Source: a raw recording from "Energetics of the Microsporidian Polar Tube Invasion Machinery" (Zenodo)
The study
The authors film live spores of the microsporidian Anncaliia algerae in a polar tube firing (germination) assay. The polar tube is the invasion apparatus of the spore. Methylcellulose thickens the medium and raises its viscosity; 0% is the control, and 0.5, 1, 2, 3 and 4% were also used.

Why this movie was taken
It is one of many single-spore clips collected to compare the assay across viscosities; this one is at the highest concentration. It has one greyscale transmitted-light channel (exact contrast method uncertain) and no fluorescent marker; brightness reflects refraction and focus. The field is 29.9 by 65.1 µm, 0.1524 µm per pixel, with 185 frames 7.59 ms apart (about 132 per second), from 0 to 1.40 s. Time 0 is only the start of the clip; the germination trigger, its timing and the temperature are unknown. The authors cropped the clip in space and time around one spore, and other spores may be in view. All frames were kept, with light smoothing and a fixed nonlinear contrast curve that boosts faint detail. It is a single view, so anything out of focus may be faint or missed.

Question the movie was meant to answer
In 4% methylcellulose, does a spore fire its polar tube during the clip, and if so when, how fast, how far and along what path?

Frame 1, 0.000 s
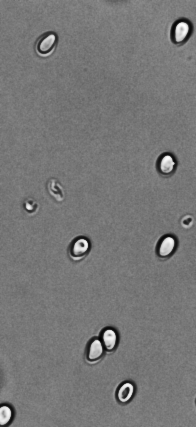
These are dormant spores of *Anncaliia algerae*, each a chitin-walled cell about 4 µm long that packs its invasion apparatus inside. From other work, the polar tube lies coiled around the spore contents, attached at the apical end to an anchoring disc. Nearby are the membranous polaroplast and, behind it, the posterior vacuole and the infectious sporoplasm with its nuclei. On germination, rising internal pressure, probably osmotic, is thought to drive the tube out through the thin apical wall. The tube turns inside out as it lengthens to many times the spore's length, and cargo travels down it toward a host cell. Thick 4% methylcellulose should increase drag on the tube's outside, so the experiment asks whether firing still occurs and how its speed, reach and path are affected.

At the start, no spore shows an extended tube. Most are intact ovoids with strongly refractile interiors, as expected of dense, unfired contents, including two touching spores in the lower part of the field. One nearby spore has a dark centre within a bright ring, and a few small, irregular bodies refract weakly; these may be spent or damaged spores, debris, or objects at another focus. The coils themselves are not resolved, so readiness to fire cannot be judged.

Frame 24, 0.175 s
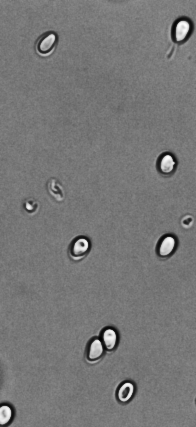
One spore near the upper edge has germinated: its polar tube has broken out through one pole, presumably the thin apical wall, and is lengthening into the thick medium. The first stub is visible by 0.061 s, and by 0.175 s a short, nearly straight process about 2-3 µm long leads away from the spore, slightly oblique to its long axis. The tip advances at roughly 15-20 µm/s on average, with no clear stall. That is well below the speeds of up to 300 µm/s reported for this species (PMC10468886), but this is only the earliest phase. Two spores filmed in the same study without methylcellulose also begin slowly, at roughly 20-40 µm/s, so viscous drag need not explain the creep.

Internal pressure is probably pushing the tube out as it everts, with new tube emerging at the tip. The spore body stays strongly refractile and keeps its shape, so most of its contents, including the sporoplasm, have probably not left. The other spores remain unfired, so germination is not synchronous here.

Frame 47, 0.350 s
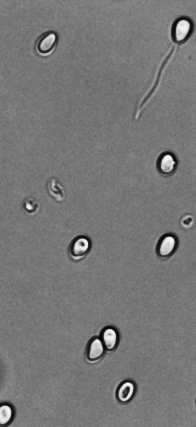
The germinating spore is now driving its polar tube out much faster: the tube grows from about 2.4 to 13 µm, roughly three spore lengths. Tip speed rises from about 35 µm/s to 55-60, then to nearly 80 µm/s and beyond, without a pause. The earlier slow advance was therefore an initial phase, not a limit set by the viscous medium.

The tube lays down a gently winding path. Its tip changes heading several times, yet bends already formed stay nearly in place. This supports eversion, with new wall added at the tip, over a finished tube being pushed outward from the spore. A stationary shaft would also feel little outside drag, which may help explain how extension accelerates even as the tube lengthens in thick methylcellulose. The tip's changed contrast at 0.350 s probably means it is tilting out of focus, so true length and speed could be underestimated.

While the neighbours hold still, the firing spore has backed about 0.2 µm away from its tube, mostly by 0.27 s. This is probably recoil, as the short tube pushes against the medium. Its body remains strongly refractile, with no sign yet of cargo leaving. No other spore fires.

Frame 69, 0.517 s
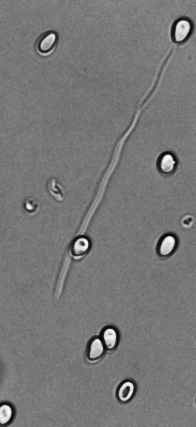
The spore's polar tube is still accelerating. Its visible length grows from about 13 to 42 µm, roughly ten spore lengths, while tip speed climbs from around 120 to nearly 240 µm/s without a pause. Even at the highest viscosity, the tube therefore fires fast.

Bends in the finished shaft stay put as new tube appears ahead of them, strengthening the case for eversion at the tip over bodily pushing of the tube. Outside drag on the stationary length would then be small. The acceleration suggests that driving pressure is still rising, or that internal resistance is falling as the coil unwinds; these frames cannot separate the two. The spore, which had backed away, meanwhile drifts most of the way back, so the recoil belonged to the slow early phase and does not grow with tip speed.

The tube passes a neighbouring spore without visibly shifting it, so it probably runs at another depth. The distal tube's broader, paler outline supports this, and tilt would make these speeds minimum estimates. The firing spore remains refractile, and no cargo has visibly emerged at the tip.

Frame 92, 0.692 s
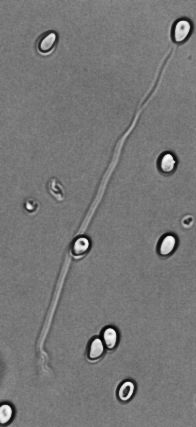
The polar tube has passed its peak speed and is close to full visible extension. Its tip slows from nearly 240 µm/s just before 0.517 s to about 170, then 100, then 35-50 µm/s, and to only 10-15 µm/s by 0.692 s, as visible length rises from about 42 to 54 µm. This probably reflects falling driving pressure, depletion of the uneverted tube, or both. Medium drag alone fits poorly, because the same medium allowed acceleration earlier, although a tip tilting out of focus could hide some growth.

As the tip slows, the new tube becomes kinked and winding, while the older shaft holds its course. A spore filmed in the same study without methylcellulose crumples its distal tube in the same way, so thick medium is not needed for it. The weakly driven tip may be deflected more easily, or the distal end may be softer and buckle; the frames do not decide.

A faint dark spot in the firing spore deepens steadily from about 0.5 s, in the half opposite the tube exit, while a similar spot in an unfired neighbour stays constant. Something inside is being rearranged, possibly the posterior vacuole swelling as contents move toward the tube. No sporoplasm droplet is visible at the tip, so delivery is not shown.

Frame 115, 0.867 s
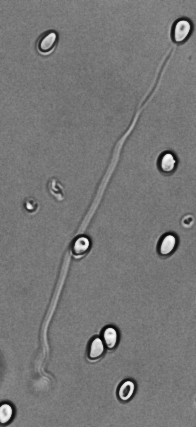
The polar tube has almost stopped lengthening, and its distal end is now curling into depth. The sharply defined tip advances only about 1 µm, but from about 0.753 s a diffuse, pale patch appears just beyond it and grows clearer, reaching roughly 3 µm across by 0.867 s. In other spores of this study the last stretch of tube folds into a loop or tangle at this stage, with or without methylcellulose, so the patch is probably distal tube lying out of focus. Emerging sporoplasm or expelled fluid is possible but less likely, because the shaft keeps its contrast; where a sporoplasm clearly leaves in those clips, the shaft fades within about 0.1 s of the main discharge.

The last several micrometres of tube also rearrange: the sharp kink opens into a smoother bend and the wall there shifts sideways by nearly 1 µm, while the shaft nearer the spore holds still. So the distal tube is flexible after it everts; internal flow or passing cargo may be straightening it, or compression relaxing.

The firing spore keeps its shape and refractile interior, but its dark spot has enlarged by about half. Contents are therefore probably still shifting inside, without clear emptying. No other spore fires.

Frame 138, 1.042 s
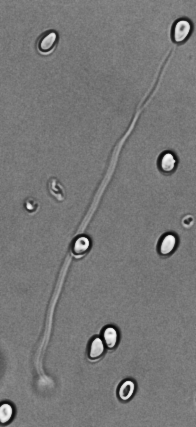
The polar tube has stopped advancing, and its end has become a compact, rounded body. Between 0.867 and about 0.928 s, the hooked tip beside the diffuse patch disappears from view, and the patch becomes brighter and joins the tube directly, about 2-2.5 µm across. A sporoplasm droplet could look like this, and in other work cargo emerges after a static phase that follows extension (PMC10381864). Yet the body hardly grows after 0.928 s and the shaft behind it keeps its contrast, unlike tubes in this study that visibly discharge. A curled distal tube seen out of focus is therefore the better reading, and delivery is not shown.

Behind this nearly fixed end, the distal tube loses its small kinks, then settles into one broad bend. Parts of it shift sideways by roughly 1 µm, while the shaft nearer the spore holds still. Pressure or cargo moving inside probably redistributes slack, perhaps with elastic relaxation, so tube motion outlasts extension.

The firing spore keeps its refractile interior while its dark spot goes on enlarging, so internal rearrangement continues after the tube has stopped. No other spore fires.

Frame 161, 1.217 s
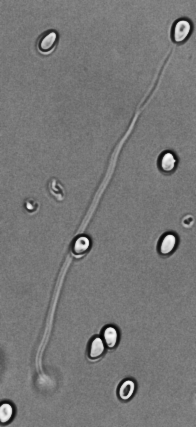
The fired polar tube rests at its full visible reach in what looks like the static phase, when extension has ended but the sporoplasm has not yet been expelled (PMC10381864). The body at its end barely changes: its pale core hardly moves and dims only slightly, while the faint dark halo around it widens from about 5.5 to 6 µm. A sporoplasm receiving cargo should grow and the tube should lose contrast as it empties, but the core does not enlarge appreciably and the shaft keeps its contrast. A curled tube end settling deeper out of focus fits better, although a small early droplet cannot be excluded.

The slow change now is inside the spore. Its dark spot keeps enlarging in the half away from the tube, to roughly twice its extent at 0.692 s, while the spot in an unfired neighbour stays constant. The posterior vacuole may be expanding, as it is thought to do to drive the sporoplasm out (PMC10381864), but the organelle is not identified here. The spore keeps its outline and bright interior and has clearly not emptied optically. The distal bend smooths by only a fraction of a micrometre, so the earlier slack has mostly relaxed. No other spore fires.

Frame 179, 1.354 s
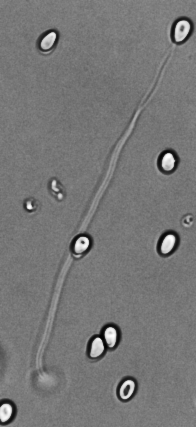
The polar tube is now static at about 54 µm, still in its resting phase, and its end body changes only slightly: the pale core broadens and softens inside a faint halo roughly 6-7 µm wide. From about 1.27 s spores and debris throughout the field change contrast together, which points to a focus shift, so neither this softening nor a slight fading of the tube shows cargo moving. The dark spot in the firing spore stops enlarging over the same interval, while the neighbour's spot shrinks, so their changes here are probably optical too.

The spore keeps its outline and refractile interior, so it has not visibly emptied. Even the distal shaft, flexible earlier, now holds its shape, suggesting that its slack has relaxed and little pressure-driven movement remains. In 4% methylcellulose, this spore therefore fired fully enough to send a gently winding tube many spore lengths away, mostly within about 0.7 s. It shows none of the abrupt tube fading and rapid droplet growth by which other spores in this study visibly release their sporoplasm. No other spore fires.

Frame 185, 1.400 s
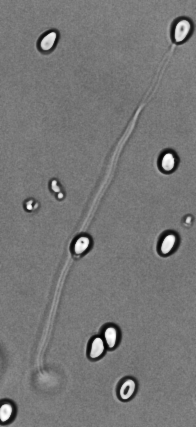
The polar tube remains fully everted and still: its course, visible reach of about 54 µm and attachment to the spore do not change, so neither extension nor relaxation of slack is detectable over this last 0.05 s. The tube and the pale body at its end lose contrast while nearby small bodies sharpen and the edges of unfired spores change too. This continuing focus shift means that the fading is not evidence of the tube emptying or of a sporoplasm dispersing.

The firing spore ends the clip with its shape and refractile interior intact, so its cargo is probably still inside or in transit. In four other spores of this study, with 0% or 4% methylcellulose, the sporoplasm comes out roughly 0.4 to 1.8 s after the tube nears full length; this clip ends about 0.7 s after that point, so discharge may simply come later. The terminal body is more likely a curled distal tube than a sporoplasm. High viscosity did not prevent rapid, long-range firing in this spore; how much it altered speed or reach requires many control spores. No other spore fired.

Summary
An *Anncaliia algerae* spore stores its polar tube coiled under a thin apical wall. On germination, internal pressure is thought to drive the tube out as it everts, making a conduit for the sporoplasm. Here one spore fires. Its tube emerges by 0.061 s and creeps at about 15-20 µm/s until 0.175 s. It then accelerates through roughly 80 µm/s near 0.350 s to nearly 240 µm/s just before 0.517 s. Extension slows to 10-15 µm/s by 0.692 s and visible advance ends by about 0.93 s. Finished shaft stays in place while new tube appears ahead, which fits tip eversion. The late distal tube kinks, then relaxes into a smooth bend by about 1.2 s. A pale terminal body appears from 0.753 s but does not grow after about 0.93 s, and the shaft keeps its contrast until a late focus shift, so the body is more likely curled tube out of focus than sporoplasm. Meanwhile a dark spot enlarges in the spore, which stays refractile. Delivery is not shown, and no other spore fires.

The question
Yes: one spore fires in 4% methylcellulose, and the movie answers this clearly. Its tube is absent at 0.000 s, first visible by 0.061 s, about 13 µm long at 0.350 s, 42 µm at 0.517 s and near its final 54-55 µm at 0.692 s. Peak speed is nearly 240 µm/s; the average from emergence to 0.692 s is about 85 µm/s. The path runs away from the apical pole, gently winding, past a neighbouring spore to a bend at the far end. Length and speed are minimum estimates, because the tube may tilt out of the single focal plane. Two spores filmed without methylcellulose show a similar slow start, fast phase and folded end, one peaking at about 350 µm/s. So few spores cannot give the effect of viscosity.

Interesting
First, the tube creeps for over 0.1 s before accelerating, and the spore backs about 0.2 µm away from it, then returns. Pressure may still be building, or the apical opening or coil may initially resist. Controls without methylcellulose also start slowly, so drag is not the only cause; the rest is a guess. The backward shift is small but absent in neighbours. Tracking many spores, while varying external osmolarity, would test whether pressure sets the length of this phase.

Second, the distal tube kinks as extension slows, then straightens after its tip has nearly stopped. It may buckle and later be straightened by internal flow or elastic recoil. I am confident of the movement, not the mechanism. Other spores fold the tube end too, then release a droplet 0.4-1.8 s after near-full extension while the shaft fades; this clip stops at 0.7 s, probably before that. A longer recording in three dimensions, with labelled tube and cargo, would settle it.

Third, a dark spot deepens inside the firing spore from about 0.5 s and enlarges until about 1.2 s, in the half opposite the tube exit. An unfired neighbour's similar spot stays constant over that time, so this is a real internal rearrangement, perhaps posterior vacuole expansion. A firing control spore shows a similar spot. Confidence is good for the change, low for the organelle. Labelling the vacuole and nuclei during firing would show what moves and whether cargo leaves.

